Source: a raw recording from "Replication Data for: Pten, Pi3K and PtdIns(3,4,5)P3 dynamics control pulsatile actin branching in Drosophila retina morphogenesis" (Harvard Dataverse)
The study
The authors film living Drosophila retinas (pupal, inferred; exact age not recorded), comparing wild-type eyes with pten, Pi3K21B and Rac1 Rac2 mutants, Rac1 overexpression and Pi3K-CAAX clones, using reporters of junctions, F-actin, myosin II, Abi, PIP3, Rac1, Pi3K and Pten. Generally, Pi3K makes the lipid PIP3 and Pten removes it; an ommatidium shows four cone cells inside two primary pigment cells, surrounded by lattice cells and bristles.

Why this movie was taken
It is one of several recordings of mosaic eyes in which Act-FLP-out GAL4 clones express a constitutively active Pi3K catalytic subunit (Pi3K-CAAX). Ommatidia are seen face-on. Green: tGPH, a GFP-tagged PH domain that senses PIP3. Magenta: UAS-RFP, marking the clones (inferred from the genotype). Overlap is white. 60 frames, interval not recorded but inferred to be 1 min; no stimulus recorded. Pixel size is given as 0.136 µm; no scale bar. Frames are smoothed z projections, drift-corrected (black margins are padding), downscaled, with fixed contrast. The eye is curved and the slab thin, so dark bands, changes in visible area or fading may be focus drift or bleaching.

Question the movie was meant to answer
How is the PIP3 sensor distributed inside and outside the marked clones, and does it change over time?

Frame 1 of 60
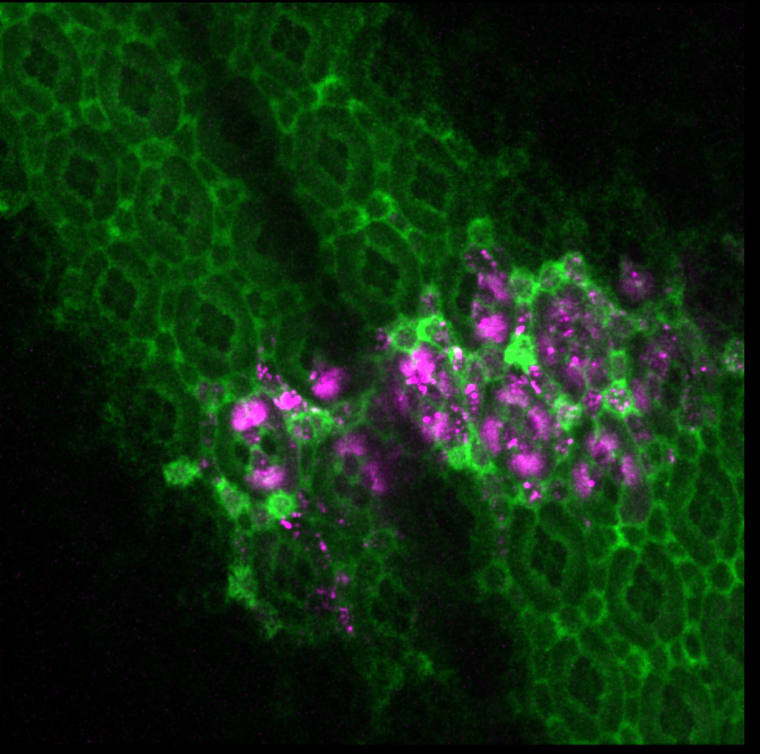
The pupal fly retina is an epithelium of repeating ommatidia, in which two primary pigment cells wrap four cone cells and a shared lattice of narrow cells and bristles fills the gaps. Pi3K makes PIP3 at the plasma membrane and Pten removes it, a balance that in other cells steers Rac and actin assembly. The experiment tips that balance in mosaic patches by anchoring an active Pi3K catalytic subunit to the membrane, leaving unmarked neighbours as an internal control.

In those neighbours, PIP3 already looks uneven: tGPH traces the lattice cell outlines and is strongest at some contacts and corners, while the primary pigment cells show a weaker, more diffuse signal and the cone cell centres are dim. Within the RFP-marked patches, many lattice-position cells carry much more tGPH, around their edges and in a few cases across the whole cell face, as expected if Pi3K-CAAX raises PIP3. Several look rounded or swollen, and the lattice is harder to follow. The response depends on cell type. RFP-rich cells inside ommatidia, probably cone cells, stay dim at their centres, yet the borders between them carry about a third more tGPH than the same borders in unmarked ommatidia, a smaller rise than in the lattice. Some of the brightest tGPH cells contain little RFP. RFP puncta may be reporter held in vesicles, so RFP brightness is not a measure of Pi3K activity. One frame cannot show whether these levels are steady or pulsing.

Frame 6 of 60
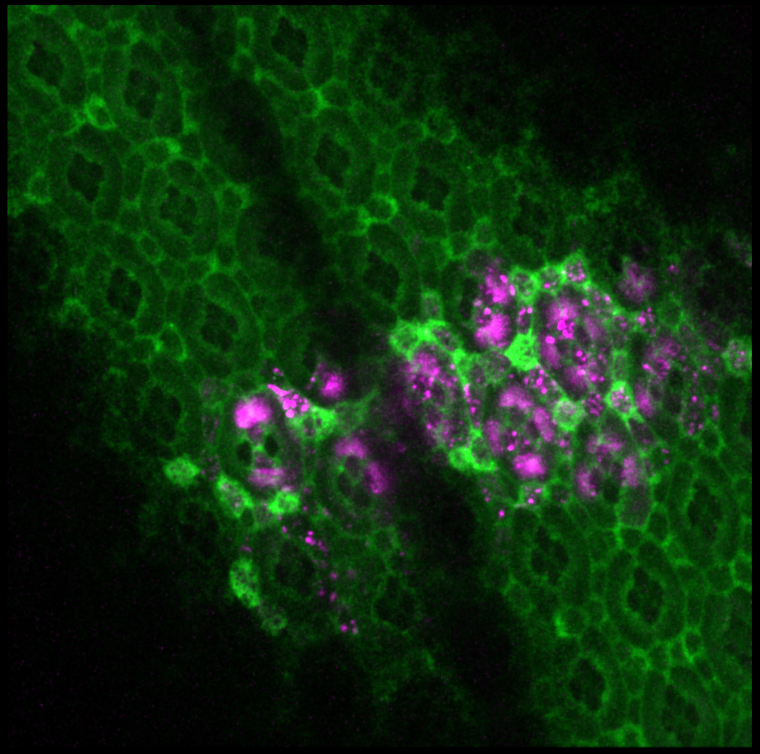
Active Pi3K appears to hold PIP3 high in the clone's lattice cells rather than driving it up in brief bursts. Over these five intervals, about 5 minutes if the inferred timing holds, the same cells stay rich in tGPH, and the brightest one, between ommatidia, remains labelled across its whole face. Their outlines still flex, so high PIP3 has not frozen them. Continuous synthesis outpacing Pten would explain this, though extra membrane folds or sensor in the cytoplasm could also brighten a cell face.

Unmarked lattice cells behave differently: tGPH at individual contacts shifts, strengthening around one small cell in the far ommatidial rows while some other corners dim. This may be local PIP3 turnover, but focus drift could mimic it.

Inside clone cells, RFP puncta rearrange from frame to frame while the broader RFP patches mostly stay put, which supports mobile vesicles. tGPH does not follow these puncta, so they are probably not major PIP3 sites.

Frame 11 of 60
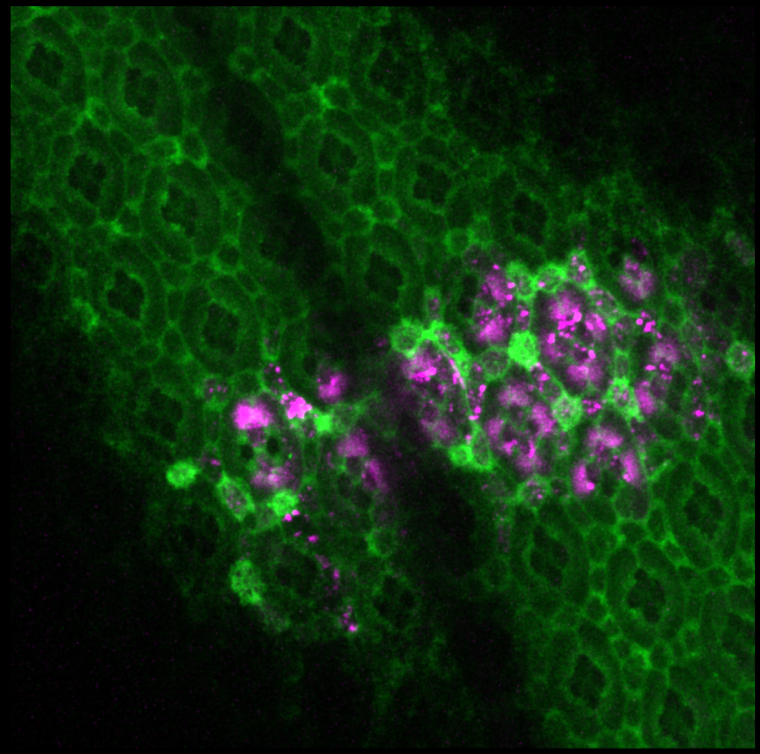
Pi3K-CAAX keeps PIP3 high in the same clone lattice cells for another five intervals, while the unmarked lattice reshuffles its PIP3 among contacts. The cell with the most tGPH, between ommatidia in the larger clone, stays bright in every frame but loses its pointed corners and becomes compact and rounder. A sensor-rich cell between the two ommatidia of the smaller clone condenses from a loose patch into a compact block, under 3 µm across and filled with tGPH. PIP3 level and apical shape can therefore vary independently here; shifting actin or myosin tension is a possible cause, unseen in this movie.

Outside the clones, several lattice cells with strong tGPH outlines at the start have dimmed, while others in nearby rows have brightened. Because neighbours change in opposite directions, focus drift or bleaching alone is a less likely explanation than local PIP3 synthesis and removal, though local tilt remains possible.

RFP puncta line up along a narrow lattice path in the smaller clone, consistent with vesicles confined within slender cells. tGPH shows no matching rise there.

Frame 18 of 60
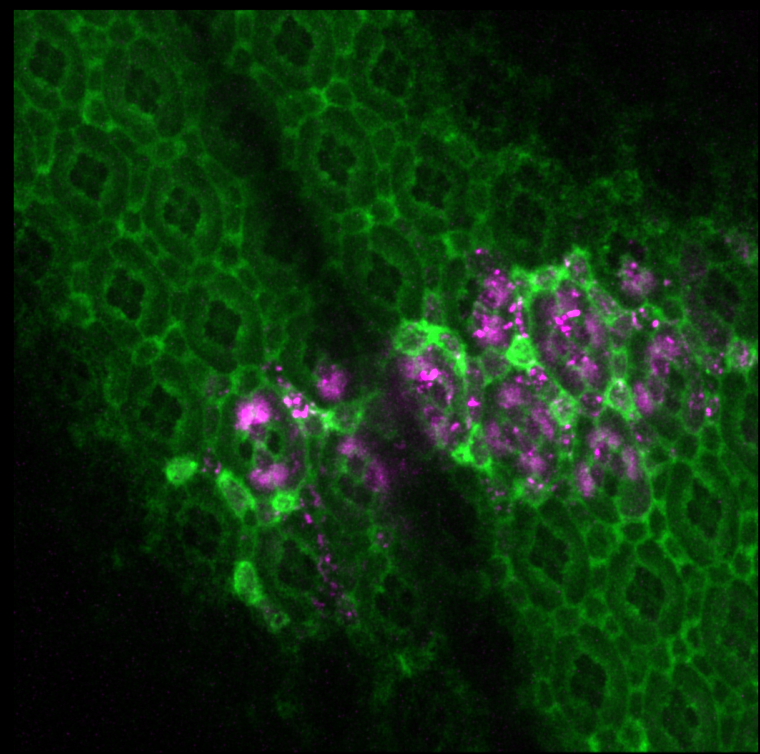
The clone's lattice cells keep more PIP3 than their unmarked neighbours, but several are changing how much apical face they expose. The sensor-rich block between the two ommatidia of the smaller clone has narrowed into a smaller wedge, a small cell below that clone's main ommatidium looks faintly ring-like, and two nearby cells have narrowed. Their borders stay bright as they shrink, so contraction of the apex is a better fit than loss of PIP3, though no cytoskeletal marker tests this. The brightest cell, between ommatidia in the larger clone, remains filled; its centre is only slightly mottled, and much of its signal is saturated, so small differences between rim and centre should not be read as a shift of PIP3 to the edges.

In the unmarked lattice, one contact several ommatidia from the clones goes through a clear PIP3 pulse. Its tGPH, already rising before frame 11, reaches about three times its resting level at frame 14 and has fallen most of the way back by frame 18. Other contacts change in opposite directions at the same time, which supports local synthesis followed by removal, probably by Pten.

The RFP puncta in the narrow path of the smaller clone stay aligned, so that arrangement lasts for many minutes.

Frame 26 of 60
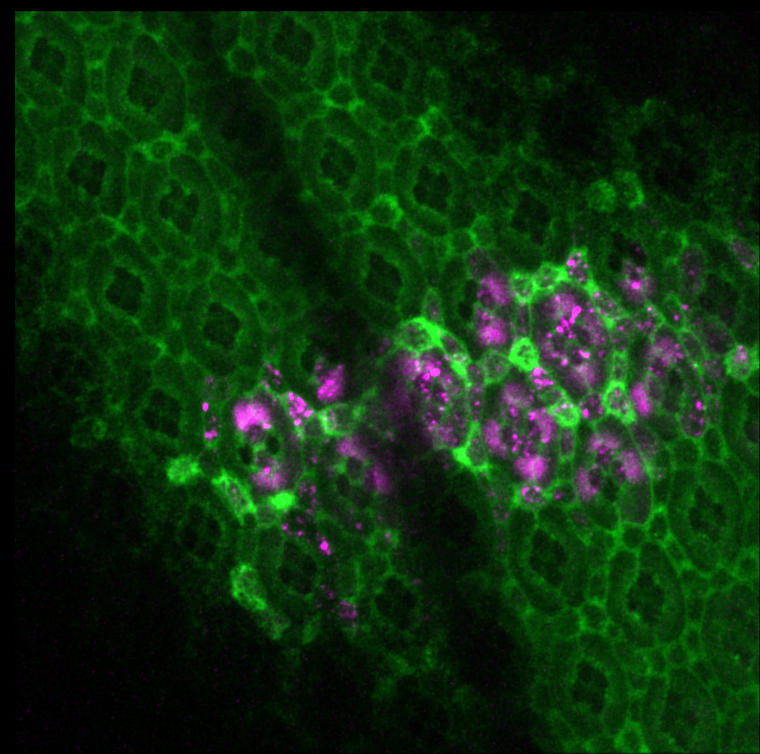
Pi3K-CAAX still keeps PIP3 high in the clone's lattice cells, but some of those cells are condensing their apical faces. In the smaller clone, the ring-like cell below the main ommatidium fills with tGPH and its face shrinks by about a sixth, while the wedge between the two ommatidia thins to a bar. At the near edge of the larger clone, a loose bright cell becomes a solid plug by frames 22 to 25 and then starts to flatten against its neighbour. Packing the same labelled membrane into a smaller apex could brighten these cells without extra PIP3; actomyosin constriction is a likely cause, unseen here. The brightest cell behaves differently: its centre dims over frames 19 to 22, refills at 23 and dims again by 26, while its outline hardly changes. Such opposite outcomes make a shared focus shift unlikely, though local tilt could contribute.

In the unmarked retina, tGPH rose in two rounded cells beyond the larger clone and at a few contacts, while other corners dimmed. The rounded pair lies where the tissue leaves focus, so their rise is weaker evidence for local PIP3 production.

The RFP puncta in the narrow path have now become sparser and less aligned, consistent with mobile vesicles.

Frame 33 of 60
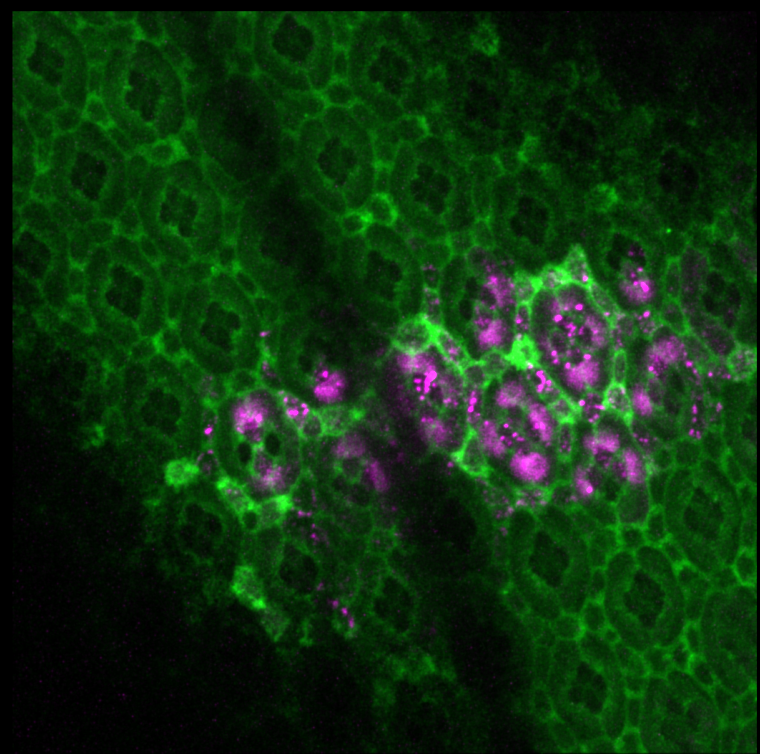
Several clone lattice cells are losing their apical faces while Pi3K-CAAX still keeps PIP3 high around them. At the near edge of the larger clone, the compact plug flattens to a sliver by about frame 29 and then leaves only a bright border on the cell beside it. Between the two ommatidia of the smaller clone, the bar thins to a single edge by frames 31 to 33 and its neighbours meet there. Below the main ommatidium, the small filled cell shrinks from about 9 to 6 µm², down to a bright corner, while the adjoining cell spreads. The cells therefore contract out of the surface while still rich in tGPH. Surplus lattice cells are normally removed by programmed death, and a small apex predicts it [PMC2895643], so elimination is one candidate; deep constriction or a slide beneath neighbours is another. The brightest cell of the larger clone instead keeps its place, refills by frames 28 to 29 and regains pointed corners.

In the unmarked lattice, two adjoining small cells between ommatidia brightened along their edges late in the interval, peaking at frame 32, then began to fade, so normal cells also raise PIP3 transiently. The rounded pair beyond the larger clone faded early although the tissue around them kept its brightness, which favours a local change, and at frame 33 the contact between them started to brighten.

RFP puncta keep moving without matching tGPH changes.

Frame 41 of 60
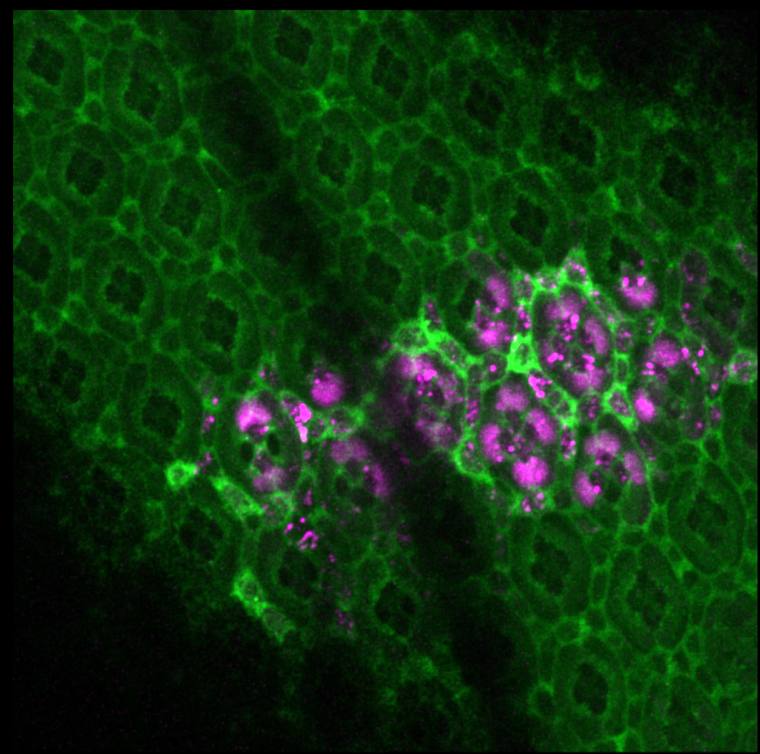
A third Pi3K-CAAX lattice cell leaves the surface. Below the smaller clone's main ommatidium, the shrunken bright corner disappears by about frame 37, and the neighbouring cell opens over its place with a thin rim and a much dimmer face. The drop in tGPH there is thus loss of a cell's apex, not a cell switching PIP3 off; whether the cell died, sank or was squeezed out is not reported by either marker. A nearby bright cell keeps its own tGPH. In the larger clone, the brightest cell widens slightly while its centre dims gradually from about frame 36, ending with a bright rim, as an apex that is flattening would.

The unmarked lattice shows clear pulses. The two adjoining cells that had brightened faded within a few frames. The contact shared by the rounded pair beyond the larger clone more than doubles, peaking around frame 36 and staying strong to frame 41, while the tissue around it brightens only slightly as focus improves. A separate contact several ommatidia away rises to a sharp peak at frame 38 and has partly declined. These separate timings suggest brief, independent bursts of PIP3 synthesis followed by removal, perhaps by Pten, although local membrane folding could contribute.

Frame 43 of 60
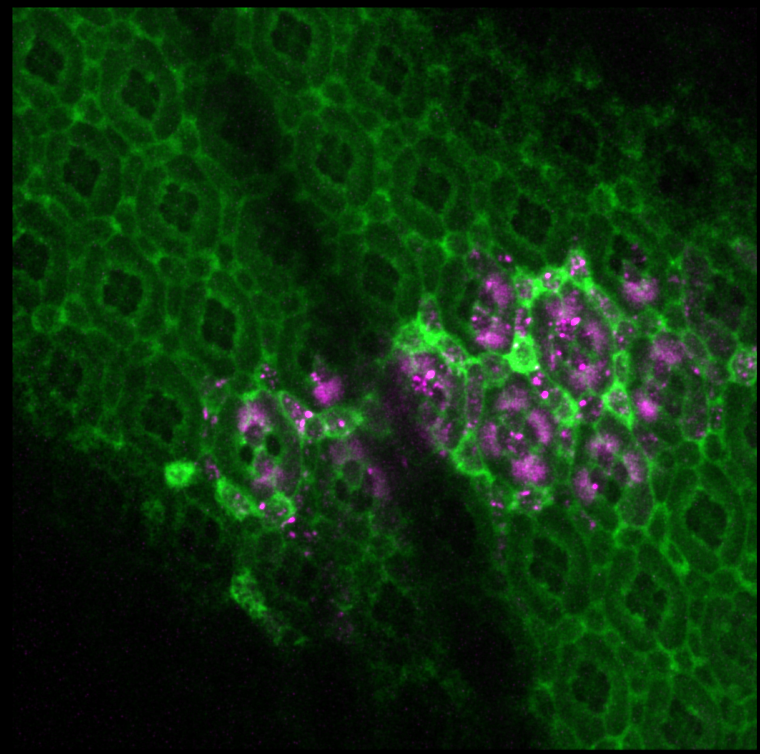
Pi3K-CAAX keeps PIP3 high in the clone's lattice cells through a change in focal depth that limits what else can be read here. Between the last two frames, RFP drops by about a quarter in all marked cone cells at once and the ommatidia beyond the larger clone blur again. A simultaneous drop across separate cells is better explained by the slab moving relative to the cells than by loss of reporter, yet the lattice cells around them stay rich in tGPH, so their excess does not depend on one exact plane.

The brightest cell in the larger clone shows a clear hollow rim, then partly refills, while a small cell bordering the smaller clone becomes round and filled. Apical folding or doming could do this, but with the shared shift these are weaker evidence than the earlier opposing changes.

In the unmarked lattice, the contact that had peaked sharply weakens further over both frames, including before the main shift, which fits the removal phase of a PIP3 pulse.

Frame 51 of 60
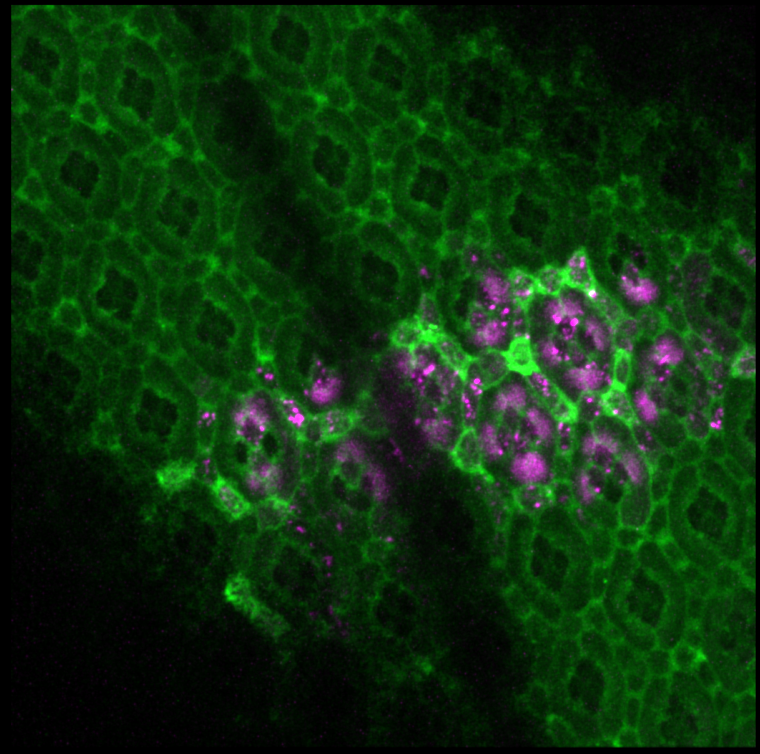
Pi3K-CAAX continues to sustain PIP3 in the clone's lattice cells, and the changes seen now are in shape and in where the sensor sits. The small cell bordering the smaller clone stays compact and filled for about three frames, then spreads modestly into an irregular, pointed outline as its tGPH dims by about a fifth. Spreading a similar amount of labelled membrane over a wider apex would produce this, although some PIP3 loss is possible. At the near edge of the larger clone, a bright mass opens into distinct outlines around dimmer centres, while the brightest cell flickers between full and rimmed without a lasting change.

Cone-cell RFP rises only slightly around frame 50 and stays about a quarter below its level before the focal shift, as if the slab had settled at a new depth. tGPH at the cone-cell borders does not change with it and stays above that in unmarked ommatidia.

Among unmarked cells, a few corners in separate rows now carry more tGPH while others weaken, consistent with continued local PIP3 turnover. RFP puncta regroup within narrow lattice cells without matching tGPH changes.

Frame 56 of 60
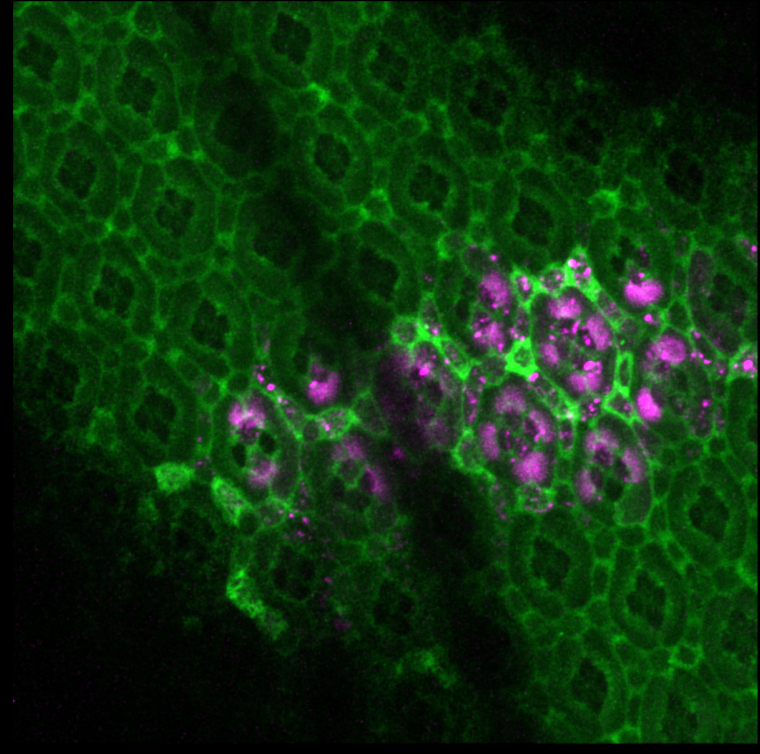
Pi3K-CAAX still holds PIP3 high in the clone's lattice cells, and several now show it mainly at their borders. In the larger clone, a mottled cell below the elongated ring opens within about four frames into a sharp triangular rim, while that ring keeps its shape. The brightest cell also opens: its outline hardly changes, but its centre dims steadily to an angular rim. Flattening or unfolding of the apex could explain both. The small cell bordering the smaller clone stays spread, at about 18 µm², and keeps its tGPH, so its earlier spreading did not begin a progressive loss of PIP3.

Among unmarked cells, a small ring-shaped cell several rows from the clones loses its strong outline, while one at the larger clone's edge gains a bright crescent around frame 54 and partly keeps it. The contact between the rounded pair beyond the larger clone strengthens again, so the same contact can raise PIP3 more than once. These opposite changes again favour local PIP3 turnover over shared fading. Cone-cell RFP brightens in several cells by the end, probably from focus, without a matching tGPH rise.

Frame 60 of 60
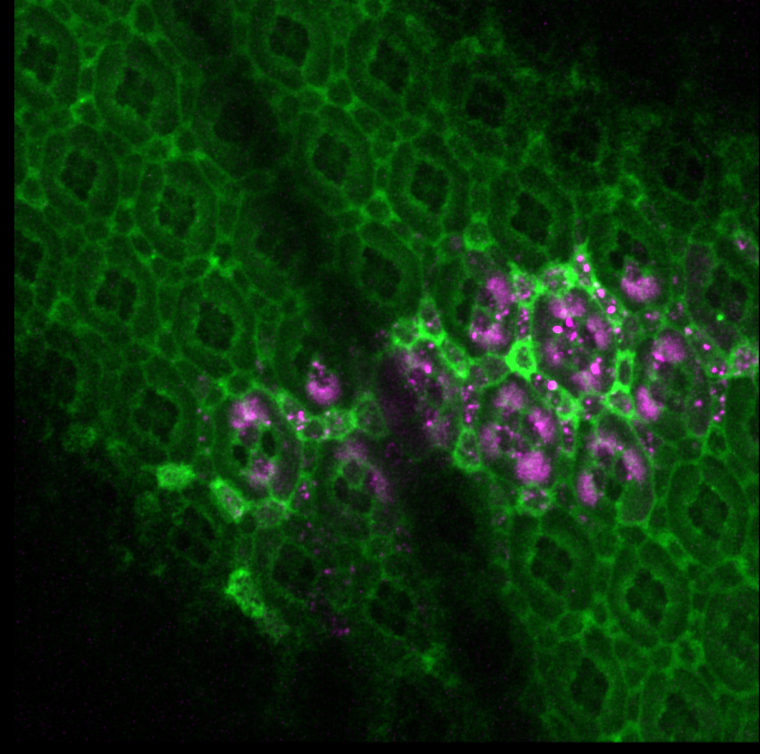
Pi3K-CAAX ends the recording still sustaining high PIP3 in the clone's lattice cells while the unmarked lattice lets it rise and fall. The brightest cell in the larger clone partly fills with tGPH for about one frame, then reopens into a rim, and its centre ends at only about half the brightness of that rim. The elongated ring and the triangular cell below it persist, so that cell's opening was not momentary. Supply probably exceeds removal by Pten while the apices keep remodelling.

In the unmarked rows, a strong corner weakens as a small cell's outline opens there, and a corner near the smaller clone brightens. This fits continued local PIP3 turnover, although changes in membrane overlap could contribute.

RFP puncta line up along a clone lattice edge without a matching tGPH rise, while several cone cells lose RFP, probably through focus. Marked cone cells remain dim at their centres but still carry more tGPH at their shared borders than unmarked cone cells do. Whether they make less PIP3 than lattice cells, clear it faster or hold it outside this slab remains unresolved.

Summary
In this retina Pi3K makes PIP3 and Pten is expected to remove it; Pi3K-CAAX tips that balance in the RFP-marked patches. Many clone lattice cells already carried excess tGPH at frame 1, and most kept it to frame 60, about 59 minutes if the inferred interval holds. Their supply was sustained, but their apices were not. Three bright clone cells shrank and left the surface between about frames 29 and 37: one at the near edge of the larger clone, one between the two ommatidia of the smaller clone, and one below that clone's main ommatidium, which went from about 13 µm² at frame 1 to 6 µm² at frame 32 and was gone by about 37 as its neighbour spread. Other clone cells opened instead: the brightest was filled for most of the first 18 frames, hollowed and refilled several times, and ended with a centre half as bright as its rim. Unmarked lattice contacts pulsed separately, for example peaking at frames 14, 32, 36 and 38 at four different places. Marked cone cells stayed dim at their centres throughout, with a modest, steady tGPH excess at their shared borders.

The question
The movie answers it partly. The spatial pattern is clear: frames 1, 18, 33, 51 and 60 all show more tGPH in many clone lattice cells, at their borders and sometimes across the face, than in unmarked lattice cells. Outside, tGPH is weaker and concentrated at some contacts and corners. It changes over time in both places. Outside, individual contacts can double or triple for several frames and fall back, and one contact beyond the larger clone did so more than once; a wild-type eye from the same study fluctuates on a similar timescale, so these pulses need no neighbouring clone. Inside, the overall excess persists, and the largest local losses of tGPH accompany cells losing their apex, not cells switching PIP3 off. Whether Pi3K-CAAX abolishes pulsing is unresolved, because the brightest cells are saturated, membrane folding and the focus step at frame 43 confound intensity, and no independent membrane marker was recorded.

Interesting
1. Three tGPH-rich clone cells condensed, brightened and left the surface as neighbours closed over them. I am confident that the apices disappeared, but not of the fate or cause. Normal pupal eyes also remove surplus lattice cells, and a small apex predicts death there [PMC2895643], so Pi3K-CAAX need not be responsible. A junction marker with a caspase reporter in full-depth stacks, counting losses inside and outside clones, would separate death, constriction and sinking.

2. RFP-rich cells inside ommatidia, probably cone cells, respond weakly: tGPH at their shared borders is about 1.4 times that of unmarked ommatidia, while the centres stay dark. They may remove PIP3 efficiently, express little Pi3K-CAAX, or hold PIP3 outside the slab. The pattern is robust; its cause is unknown. Full-depth stacks, Pi3K-CAAX staining and Pten knockdown restricted to cone cells would separate these options.

3. Some tGPH-rich cells, such as one beside the smaller clone, contain little visible RFP, while some RFP-punctate lattice cells have modest tGPH. RFP may be confined to vesicles or lie out of plane, or clones may affect neighbours. My confidence in neighbour effects is low. A nuclear clone marker plus tagged Pi3K-CAAX would settle cell identity, and measuring tGPH against distance from the clone would test spread.

